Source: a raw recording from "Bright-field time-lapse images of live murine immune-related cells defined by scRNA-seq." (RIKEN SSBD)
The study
Single live mouse cells were filmed in bright field, then isolated by an automated cell picker and profiled by single-cell RNA sequencing, which gave each cell its type. One set covers three cell lines (T cell, leukemia, hematopoietic progenitor); the other covers primary peripheral blood mononuclear cells (CD4+ T, CD8+ T and B cells).

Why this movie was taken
It is one of many recordings in a collection that pairs label-free images of a living cell with its sequencing-defined type. It was not chosen for any event and may be uneventful. It shows one primary B cell; no treatment, stimulus or control is recorded. Greyscale transmitted light, one focal plane, Nikon Ti2-E, 20x objective; brightness is optical contrast and depends on focus, not a reporter. 30 frames, 1 min apart, 0 to 29 min. The field is a 32 x 32 µm crop, enlarged 4x (0.08 µm per pixel as shown), with fixed contrast and no averaging or dropped frames. The crop appears to be re-centred on the cell in each frame (inferred), so travel cannot be read. Medium, temperature and substrate are unknown.

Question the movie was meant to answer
What do the outline, size and internal bright-field texture of this cell look like, and do they change over 29 min?

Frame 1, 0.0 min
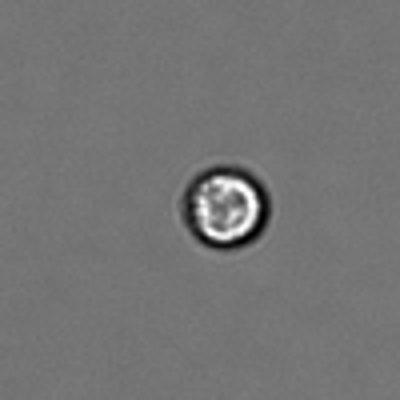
This primary mouse B cell is in a rounded, apparently unpolarised state, as expected of a resting lymphocyte that is not crawling. Its outline is nearly circular and about 7 µm across including the dark rim. That is close to the mean volume measured for mouse blood B cells, 133 fL, which as a sphere would be 6.3 µm across (PMC5532204), and well below an activated blast. In such cells a large nucleus of mostly condensed chromatin nearly fills the cell, leaving a thin shell of cytoplasm with few mitochondria. A cortical actin network beneath the membrane, tethered by ezrin-family proteins, keeps the cell round and supports short microvilli. Antigen or chemokine signals can loosen and reorganise that cortex, letting the cell spread or polarise.

The recording asks whether this unlabelled cell holds its shape, size and internal texture for 29 min before sequencing. Contrast comes from refraction, and the rim itself is a diffraction edge that would turn bright on the other side of focus, so neither the membrane nor the nuclear edge can be placed with confidence. The patchy interior probably combines chromatin clumps with overlying organelles. The rim is smooth around most of the cell but paler on one flank, where the interior is also more granular and the outer edge is not clearly displaced; this could be gathered cytoplasm, a slight tilt or a protrusion too small to resolve. The cell shows no large blebs, shrinkage or fragmentation, so nothing suggests it is dying, though one frame cannot establish viability.

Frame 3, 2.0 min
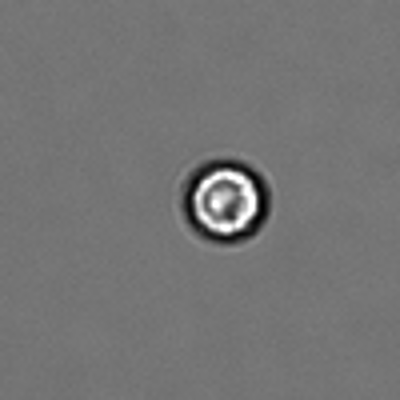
The B cell keeps its round shape and its size over these two minutes, so its cortex is still holding it under even tension, with no sign of spreading or polarising. Its interior, however, looks different at each minute. The scattered patches gave way to a few dark areas split by a paler band at 1 min, and now to one compact bright spot beside a dark patch, inside a more even ring.

Chromatin in a resting nucleus is not expected to rearrange this completely in a minute. More probably the whole cell is rolling, as a weakly attached sphere can, and presents a new face each time; a small focus shift or organelle movement could add to this. The soft, granular flank was gone by 1 min, which fits a tilt or a brief protrusion that retracted. The outline now has a slight corner on another side, too small to call a new protrusion.

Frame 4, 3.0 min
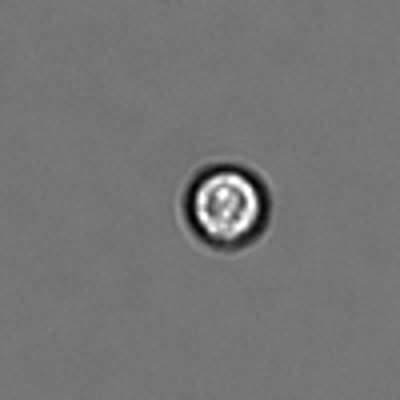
The B cell has become slightly asymmetric. One pole now reaches outward by only about 0.1-0.2 µm, less than this objective resolves, while its width and overall size barely change. At that pole the dark rim is softer and the bright ring inside it is broken up and granular, much like the soft flank at 0 min. Its return suggests a real local feature of the cell rather than a one-off.

One explanation is a fixed asymmetry. Lymphocytes often have an off-centre nucleus, with mitochondria, Golgi and centrosome gathered in the thicker cytoplasm on one side, and rolling would carry that side in and out of profile. The other is a small protrusion formed where the actin cortex or its membrane tethers briefly loosen. The interior has been replaced again, now with two bright spots between darker flanks, which fits rolling but does not exclude organelle movement or a focus shift. Nothing shows sustained polarisation or spreading.

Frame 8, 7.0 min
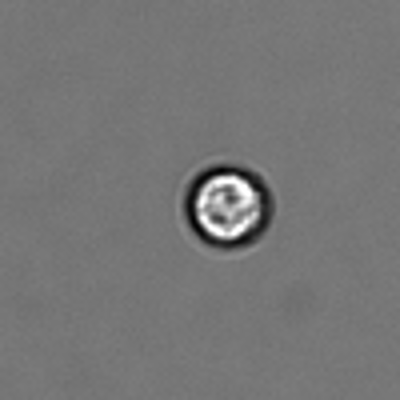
The B cell keeps its size and near-round shape, but its softer, granular side does not stay put. The side that tapered at 3 min is smooth again at 4 min, while the inner bright ring is now broken up near the opposite pole. By 5 min the cell is almost evenly round. At 6 min a gap opens in the ring on a third flank, and at 7 min the rim there is softer and bulges slightly.

A single organelle-rich side carried around by rolling would explain this, and the interior pattern again changes every minute. Short-lived protrusions at different cortical sites would too, and one-minute sampling cannot follow the feature from place to place. The last flank developing over two consecutive frames gives local cortical loosening some weight, though slower rotation would look similar. Either way, no side stays dominant, which argues against the stable front and rear of a migrating lymphocyte.

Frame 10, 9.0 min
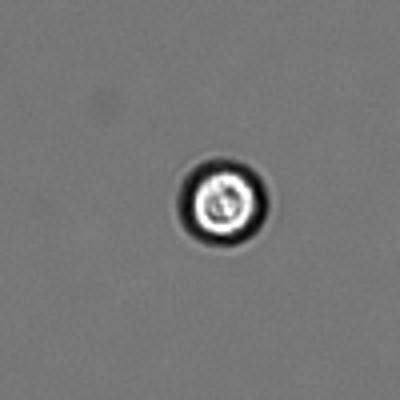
The B cell restores an even outline as its soft flank subsides. At 8 min the ring on that side has closed, leaving only a shallow notch and slightly thickened rim, and by 9 min the flank is smooth. Followed from the first gap at 6 min, this feature rose and faded in place over about three minutes. That would fit a small protrusion pulled back as cortical actin and myosin II rebuild beneath it, since blebs in other cells retract over one to two minutes (PMC4632591). The outer edge was displaced by less than about 0.1 µm, however, so slow rolling of an organelle-rich side remains just as possible.

At 9 min the bright core is about 3-6% narrower and the dark rim nearly a fifth thicker all round, while the outer diameter is about 2% larger. The cell is therefore not shrinking. It has probably shifted in height relative to the focal plane, or rounded up so that it refracts more strongly. The interior pattern has changed again, but part of that may now be focus.

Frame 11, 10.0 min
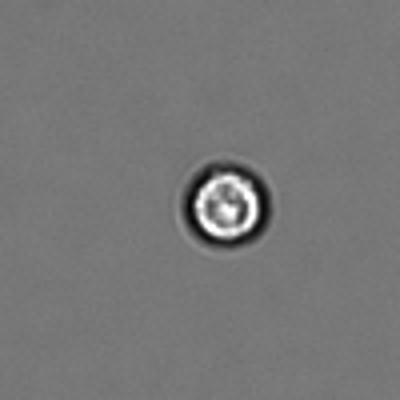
The B cell most likely moved back in height relative to the focal plane, rather than changing volume or tension. Its bright core has widened again by about 5% and the dark rim has thinned by about 15%, while the outer diameter changes by only about 1%. A reversal this quick and even weakens the idea at 9 min that the cell had rounded up; a small bob of a loosely held sphere, or focus drift, explains both frames better.

The cell surface is less even than a minute ago. Two small irregularities, about a sixth of the circumference apart, interrupt the inner ring, and the rim is distinctly paler at one of them. These could be tiny ruffles or blebs where the cortex has briefly loosened, or organelles coming into profile as the cell tilts. The interior now has one large off-centre bright spot between dark flanks, again compatible with rolling plus refocusing. The cell still shows no spreading or lasting polarity.

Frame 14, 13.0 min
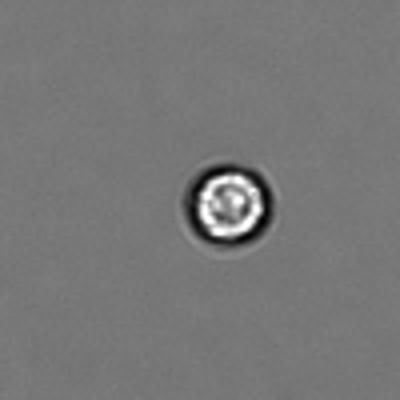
The B cell keeps its size and rounded form, while small surface irregularities continue to appear and disappear without building into a protrusion. The two seen at 10 min are gone by 11 min, when the inner ring is notched near the opposite pole instead. At 12 min a neighbouring flank has a softer, slightly bulged rim; by 13 min that flank is smooth, the ring is beaded around much of the cell, and the rim softens faintly on yet another side.

The interior is also replaced each minute, its brightest spot lying on opposite sides of centre at 12 and 13 min. Rolling need not be active: thermal motion alone should turn a free sphere this size in water by some tens of degrees per minute, though nearby substrate or adhesion would slow it. Brief cortical loosening could still produce some of the bulges. Neither explanation requires activation, and no lasting front or spreading has appeared.

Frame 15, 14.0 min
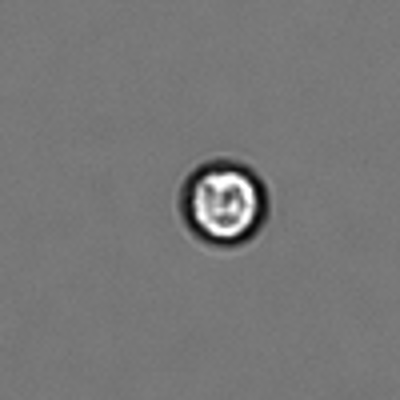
The B cell stays rounded and essentially the same size, but one pole now carries a small surface irregularity. The bright ring is notched inward there by about 0.1 µm, and the rim outside it is thicker and softer, much like the shallow notch at 8 min. A small patch of membrane may have lifted where its attachment to cortical actin weakened, or an organelle-rich side may have turned into profile. The faint softening seen on another flank at 13 min has not grown into a protrusion.

The beading around the ring has merged into a smoother, broader band, and the interior now shows three dark patches separated by bright bridges. The bright core is slightly oval, but no more so than at 4, 9 or 11 min, and the outer outline is not correspondingly stretched, so this is not polarisation. Rolling with a small height change probably explains most of this, since the rim is also slightly thicker overall; an outline about 1% wider is too little to indicate swelling.

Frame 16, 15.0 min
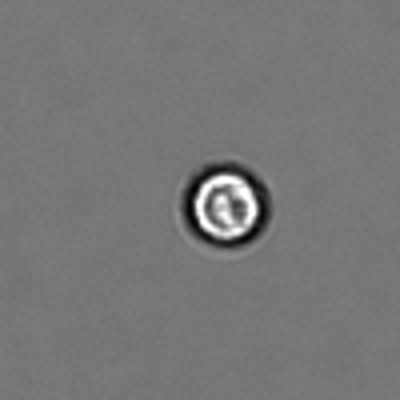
The B cell has smoothed the inner edge at its notched pole within a minute, without changing size. The bright ring there is now continuous. The core remains as slightly oval as at 14 min while the cell has not elongated, so that oval is not the start of polarisation. The rim over that pole remains a little uneven, and a neighbouring flank, about a sixth of the circumference away, now has a softer, mottled rim.

The cell may have pulled in one small membrane irregularity while its cortex loosened nearby, or one irregular patch may have been carried round as the cell turned; a single one-minute step cannot separate these. The three dark patches inside have been replaced by an elongated bright band between a dark crescent and a compact dark patch. A change this complete in an otherwise stable cell again favours rolling over rearrangement of the nucleus, with some focus change possible.

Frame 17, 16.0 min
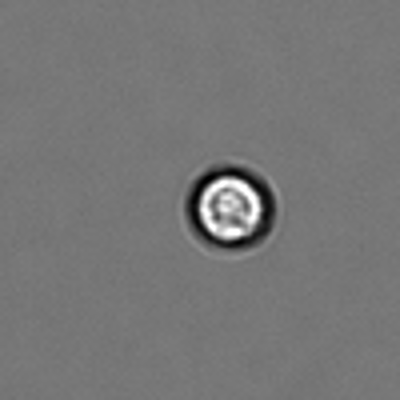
The B cell stays round and the same size, but its small surface irregularity now appears on another flank. The mottled rim seen at 15 min has mostly evened out. About a fifth of the circumference further on, the inner ring is notched and the rim outside it is thicker and patchy.

From 14 to 16 min, the irregular site has moved the same way round the cell, by roughly a sixth and then a fifth of a turn. This gives some support to one patch being carried by rotation, though three frames could also catch separate, short-lived loosenings of the cortex.

The interior has changed from a band between two dark areas to an off-centre bright region under a broken dark arc, with a bright patch near the opposite pole. In-plane turning alone would not produce that, so the cell has probably tilted too. The arc may follow part of an eccentric nucleus, with thicker cytoplasm on the other side, but without a nuclear label that is a guess.

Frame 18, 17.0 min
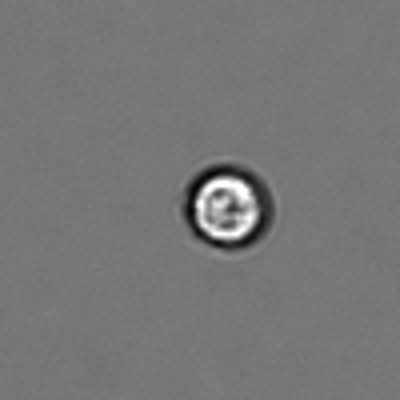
The B cell has become lopsided along one flank without growing. There the dark rim has widened into a paler, blurred crescent, while the rim opposite is thinner and has slight corners. The overall diameter is the same to about 1%, so the cell has not swollen or spread.

The crescent widens mainly inward: the bright core has drawn back from that edge by about 0.1-0.2 µm, while the outer edge has moved out by well under 0.1 µm. A bleb, in which the membrane lifts from a locally loosened cortex, should push the outer edge out, so a resolvable one is not evident. More probably the cell has tilted so that this flank lies at a different height, or clear cytoplasm lies there between an off-centre interior and the membrane; the slightly wider bright core makes some height or focus change plausible.

The crescent lies beside the narrow notch seen at 16 min and is much broader, so the irregularity has not simply been carried round unchanged. The interior now has a dark wedge pointing toward the crescent and two separate dark patches, again suggesting tilt. One frame of asymmetry is not yet polarisation.

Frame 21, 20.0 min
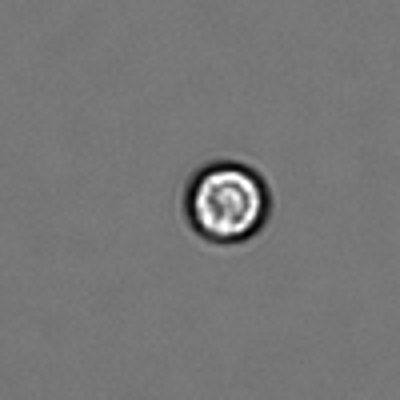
The B cell loses its lopsided crescent within a minute and is evenly round again by 20 min, at the same size to within a few percent, so 17 min was not the start of polarisation. At 18 min that flank is smooth, but roughly a sixth of the circumference away the bright ring is broken and the rim softer. By 19 min this gap has closed too. A shallow bulge could have been pulled back by the recovering cortex while another site loosened, or rolling could have carried one irregular patch round and then out of profile.

The interior changes from two dark patches split by a bright strip, to an off-centre bright spot, to a dark horseshoe around a paler centre, again favouring tilt. The horseshoe could trace the edge of an indented or eccentric nucleus, with organelle-rich cytoplasm at its open end, but that is a guess: a refracting sphere can produce similar inner rings. The slightly softer rim near that opening is too slight to call a new protrusion.

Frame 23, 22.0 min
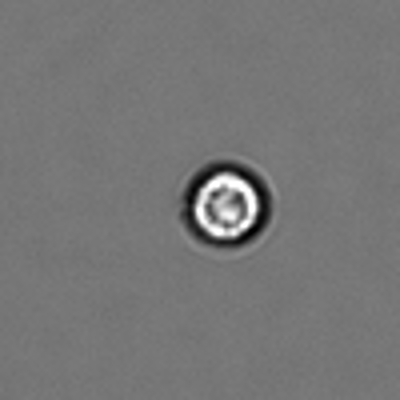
The B cell briefly loosens one flank and then evens it out, while a much smaller irregularity appears almost opposite. At 21 min the rim on the first flank is paler and slightly wider, with little or no outward displacement, and the bright ring inside it is broken and granular. By 22 min that flank is smooth. This could be a shallow bulge retracted within a minute as cortical actin recovered, or an organelle-rich side that rolled out of profile. The soft site at 20 min did not develop.

The new feature is a notched nub, only about 0.1-0.2 µm high, outside an intact inner ring. It could be a microvillar tuft, a tiny bleb or an attached particle; at this resolution they cannot be separated.

The rim is only about 5% thicker than a minute ago and the outline about 1% wider, much less than at 9 min, so any height change is small and nothing indicates swelling. The horseshoe of 20 min has given way to a nearly closed, beaded dark ring around a bright spot. It could mark a nuclear edge, but a nearly spherical cell can produce a similar ring by refraction alone.

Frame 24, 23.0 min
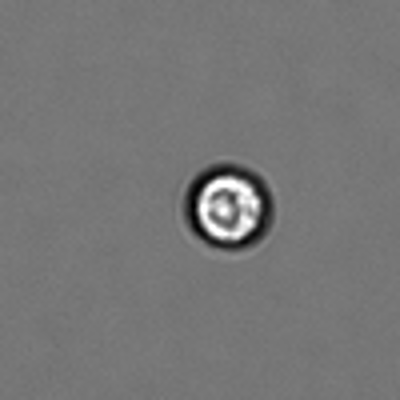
The B cell now looks internally lopsided while its outline stays nearly round and its size holds within a few percent. The dark inner ring, roughly centred a minute ago, is smaller and shifted away from one flank, leaving a broad bright zone there with several granules. That flank lies roughly where the rim loosened at 21 min, so one organelle-rich side may have rolled out of profile and back, although a separate rearrangement is possible.

The rim is as wide as at 22 min, yet the ring is no longer concentric with it. A uniform refracting sphere would not give that, so a refraction-only reading of the ring is weakened. An eccentric nucleus with mitochondria and other organelles in the thicker cytoplasm beside it is a plausible guess, still unproven without a label.

The nub has disappeared: a tiny bleb or microvillar tuft may have retracted, or the cell turned it out of profile. The rim beside the granular zone is slightly softer, but no protrusion or spreading has formed.

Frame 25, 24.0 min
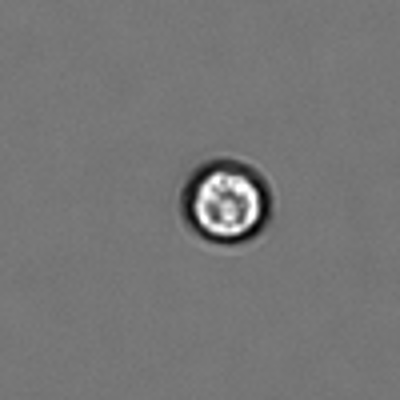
The B cell may have turned by about a quarter revolution in this minute, carrying its internal asymmetry with it. The granular zone now lies about 90° around from where it was, and the dark inner structure is again displaced to the opposite side, while size and near-round outline hold. Granules and dark structure shifting together would fit rotation of the whole cell and an eccentric nucleus facing organelle-rich cytoplasm. The finer pattern does not confirm it: turned by that angle, the two interiors match no better than many unrelated frames of this cell. Tilt, a focus change or two separate rearrangements therefore remain open. The dark ring has also opened into a horseshoe with a separate patch.

The horseshoe now opens away from the granules, which weakens the guess at 20 min that organelles gather at its open end.

Over the granular zone the rim is thicker and paler, and the inner ring is notched by about 0.2 µm while the outer edge has not moved out. That favours a tilted side, or granular cytoplasm in profile, over a bulge of the membrane. A second, smaller softening on a neighbouring flank is too slight to interpret. No lasting protrusion or spreading is visible.

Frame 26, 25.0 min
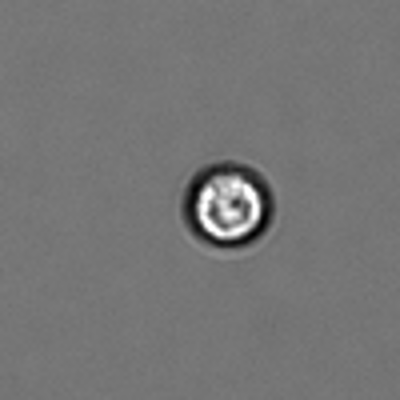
The B cell turned very little in this minute, and for the first time its interior is largely preserved from one frame to the next, so it was neither rolling nor tilting much. The granular zone stays at the same pole, with dark patches still on both flanks opposite it. At that pole, however, the inward notch has become a broader, dimmer, mottled gap in the bright ring, and the rim outside it is pale and uneven without clear outward displacement. With so little turning, rolling alone explains this poorly. Organelles or cytoplasm shifting beneath the membrane, or cortex loosening too slight to resolve, could do it, and a small tilt could still contribute.

The dark horseshoe now appears to open toward the granules, with a compact dark spot inside its opening. The opening seemed to point the other way a minute ago although the cell hardly turned, so its direction rests on small contrast changes and cannot settle whether a nucleus faces the organelles.

The outline is about 1% wider with a slightly thicker rim, more likely a small height change than swelling. The cell shows no spreading.

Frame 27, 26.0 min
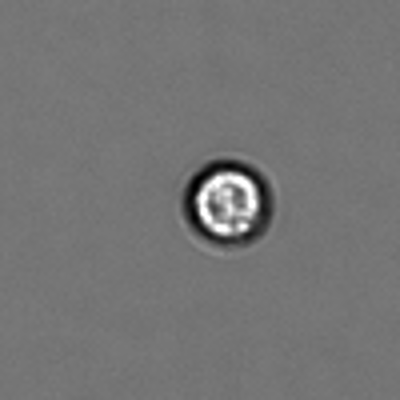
The B cell evens out its granular pole within a minute and shows a new irregularity almost exactly opposite, at unchanged size. The bright ring is continuous where it was mottled at 25 min. On the far side the ring is now split by a dark cleft beside an isolated bright spot, and the rim outside is thicker and paler, displaced outward by only about 0.1 µm.

If this is the same organelle-rich side, the cell turned or tipped over much further than thermal motion would usually carry it in a minute, so a medium current or a push from the substrate would probably be needed. Nothing in the interior confirms such a turn, since no rotation brings the two patterns into good register. Otherwise, the first pole recovered while the cortex loosened elsewhere. The new site is narrower and less granular, which slightly favours separate sites, although tilt could change its look.

The dark horseshoe has become two patches flanking a winding bright band, so an eccentric nucleus is not evident in this view. No lasting polarity or spreading has formed.

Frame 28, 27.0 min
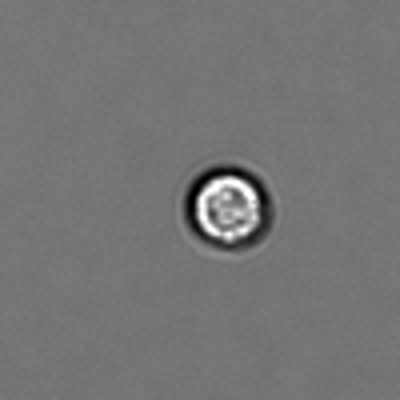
The B cell appears to have turned very little this minute, so its changing edge is harder to blame on rolling. For the second time in three minutes the interior is largely preserved, as between 24 and 25 min: a bright spot beside a dark patch near one pole, and another dark patch on the opposite flank, keep nearly the same positions.

The paler, thicker rim also stays on the same flank, displaced outward by little more than 0.1 µm. The bright ring beside it has become beaded, and the cleft has largely closed. A small bright bead now projects outward from the ring, roughly 30° around from the isolated spot at 26 min, without a matching protrusion of the outer outline. It could be a vesicle or granule moved beneath the membrane, or a tiny local membrane fold; bright field cannot separate these.

Cortical loosening over this flank is plausible, though a slight tilt could still contribute. Size holds within a few percent, and two frames of one-sided softness without spreading are not polarisation.

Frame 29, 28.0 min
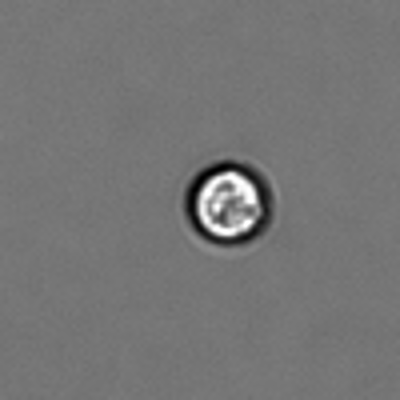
The B cell has largely firmed up the flank that was soft for the last two frames, while its size holds within a few percent. The rim there is darker and more even, as expected if a shallow bulge was drawn back by recovering cortical actin. The recovery is incomplete, though: on the same flank the beaded inner ring now has one clear gap, where dark internal material reaches the edge beneath a small outward corner. Organelles or part of the nucleus may lie against a locally thin or loosened cortex, or that side may be tilted.

The bright bead is gone and the ring is continuous there, so it was short-lived or has turned out of view. The interior is again replaced, by a dark cap near one pole and a branched dark structure reaching the gap. The relative stillness at 27 min therefore did not last; tilt probably resumed, and it could also explain part of the rim's change. The bright core has slight corners, but the outer outline stays round, so the cell has not polarised.

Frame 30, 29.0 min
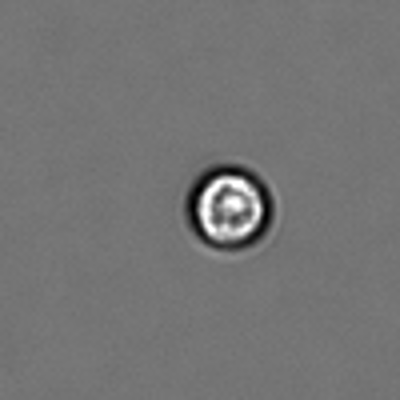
The B cell ends the recording rounded and at the same size to within a few percent, having closed the gap at its edge within a minute. The bright ring is continuous there, the outward corner is gone and the rim is even, so the cortex may have recovered or the cell turned that side out of profile. Nearly a quarter turn away, the ring is slightly dimmer and mottled, without a clear bulge.

The branched interior has given way to a beaded dark ring, open toward the mottled side, around an off-centre bright spot. Rings of this general kind were seen at 20 and 22 min, but in detail the views match no better than many unrelated frames, so they do not show that one lasting structure keeps returning. An eccentric or indented nucleus seen as the cell rolls is possible; refraction by a nearly spherical cell could also give such rings, and the rim has not clearly thickened, so height change alone explains this one less well.

Over 29 min, size and overall shape held while texture and small edge irregularities kept changing. The cell showed no sustained polarity, spreading or overt death, consistent with a resting B cell, though not proof of its state.

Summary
A resting B cell stays round because cortical actin, tethered to the membrane by ezrin-family proteins, holds its surface under tension around a nucleus that nearly fills it; in resting lymphocytes a considerable share of these tethers is constitutively active (PMC7073024). This cell kept a near-circular outline, 7.0-7.3 µm across including its rim, from 0 to 29 min. Within that stable form its interior looked different at almost every minute, too completely for a condensed nucleus to have rearranged; the cell was probably rolling or tilting, with small height or focus changes (clearest at 9-10 min). Only two steps largely preserved the interior, 24-25 and 26-27 min. No step shows a clear rotation: a granular zone and a displaced dark structure shifted by about a quarter turn at 23-24 min, but the detailed patterns do not match better than unrelated frames.

Its edge also softened at changing sites, including 0, 3, 6-8, 17, 21 and 24-28 min, each evening out within one to three minutes. At most of these the rim became paler or the bright core drew back, while the outer edge moved by less than about 0.1 µm; 3 and 26-27 min, and the nub at 22 min, are the largest displacements, at 0.1-0.2 µm. These may be very shallow blebs retracted by actin and myosin, or an organelle-rich side tilting into profile. No stable front, spreading, sustained swelling or fragmentation appeared.

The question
The movie answers this partly. Outline and size are answered clearly: the cell is nearly circular, and its diameter stays within about 2% of its mean, as 0, 10 and 29 min show. A slight elongation of about 5% keeps one direction in every frame and lies nearly at right angles in three other B cells of the collection filmed with a bright rim, so it is probably optical and not polarity. Departures are small and reversible, such as the pale crescent at 17 min, gone by 18 min. A CD4+ T cell in the same collection departs from round about three times as much, so a change of that kind would have been visible here. Texture clearly changes, from scattered patches (0 min) to a bright off-centre spot (10 min), a horseshoe beside granules (24 min) and a beaded ring (29 min). Other B cells in the collection also change texture between most frames, so this is not peculiar to this cell. What that change means is not answered: one focal plane, one frame per minute and no label cannot separate rolling, refocusing and organelle movement. Nor can one cell show which features identify B cells.

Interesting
1. The cell's edge repeatedly softens and recovers. The best candidates for real edge activity are 24-25 and 26-27 min, when the ring or rim changed while the interior held still. This could be low-level blebbing in an unpolarised cell. Confidence is low, because outward displacement is at or below resolution and tilt can mimic it. Imaging membrane and F-actin every few seconds, with and without a myosin II inhibitor, would test it.

2. The cell may have an internal asymmetry, with an eccentric or indented nucleus facing organelle-rich cytoplasm (23-25 min). Confidence is low to moderate for an asymmetry and low for its identity, since ring-like views at 20, 22 and 29 min do not match in detail. Live DNA and mitochondrial dyes in z-stacks would show it.

3. The cell seems to reorient irregularly, changing its interior in most minutes but little at 24-25 and 26-27 min. Weak, intermittent adhesion with thermal motion or medium currents could explain this. Confidence is moderate for the uneven pace and low for rotation as its cause. Fast 3D imaging of cells on inert and adhesive surfaces, alongside fixed cells, would separate passive from active turning.

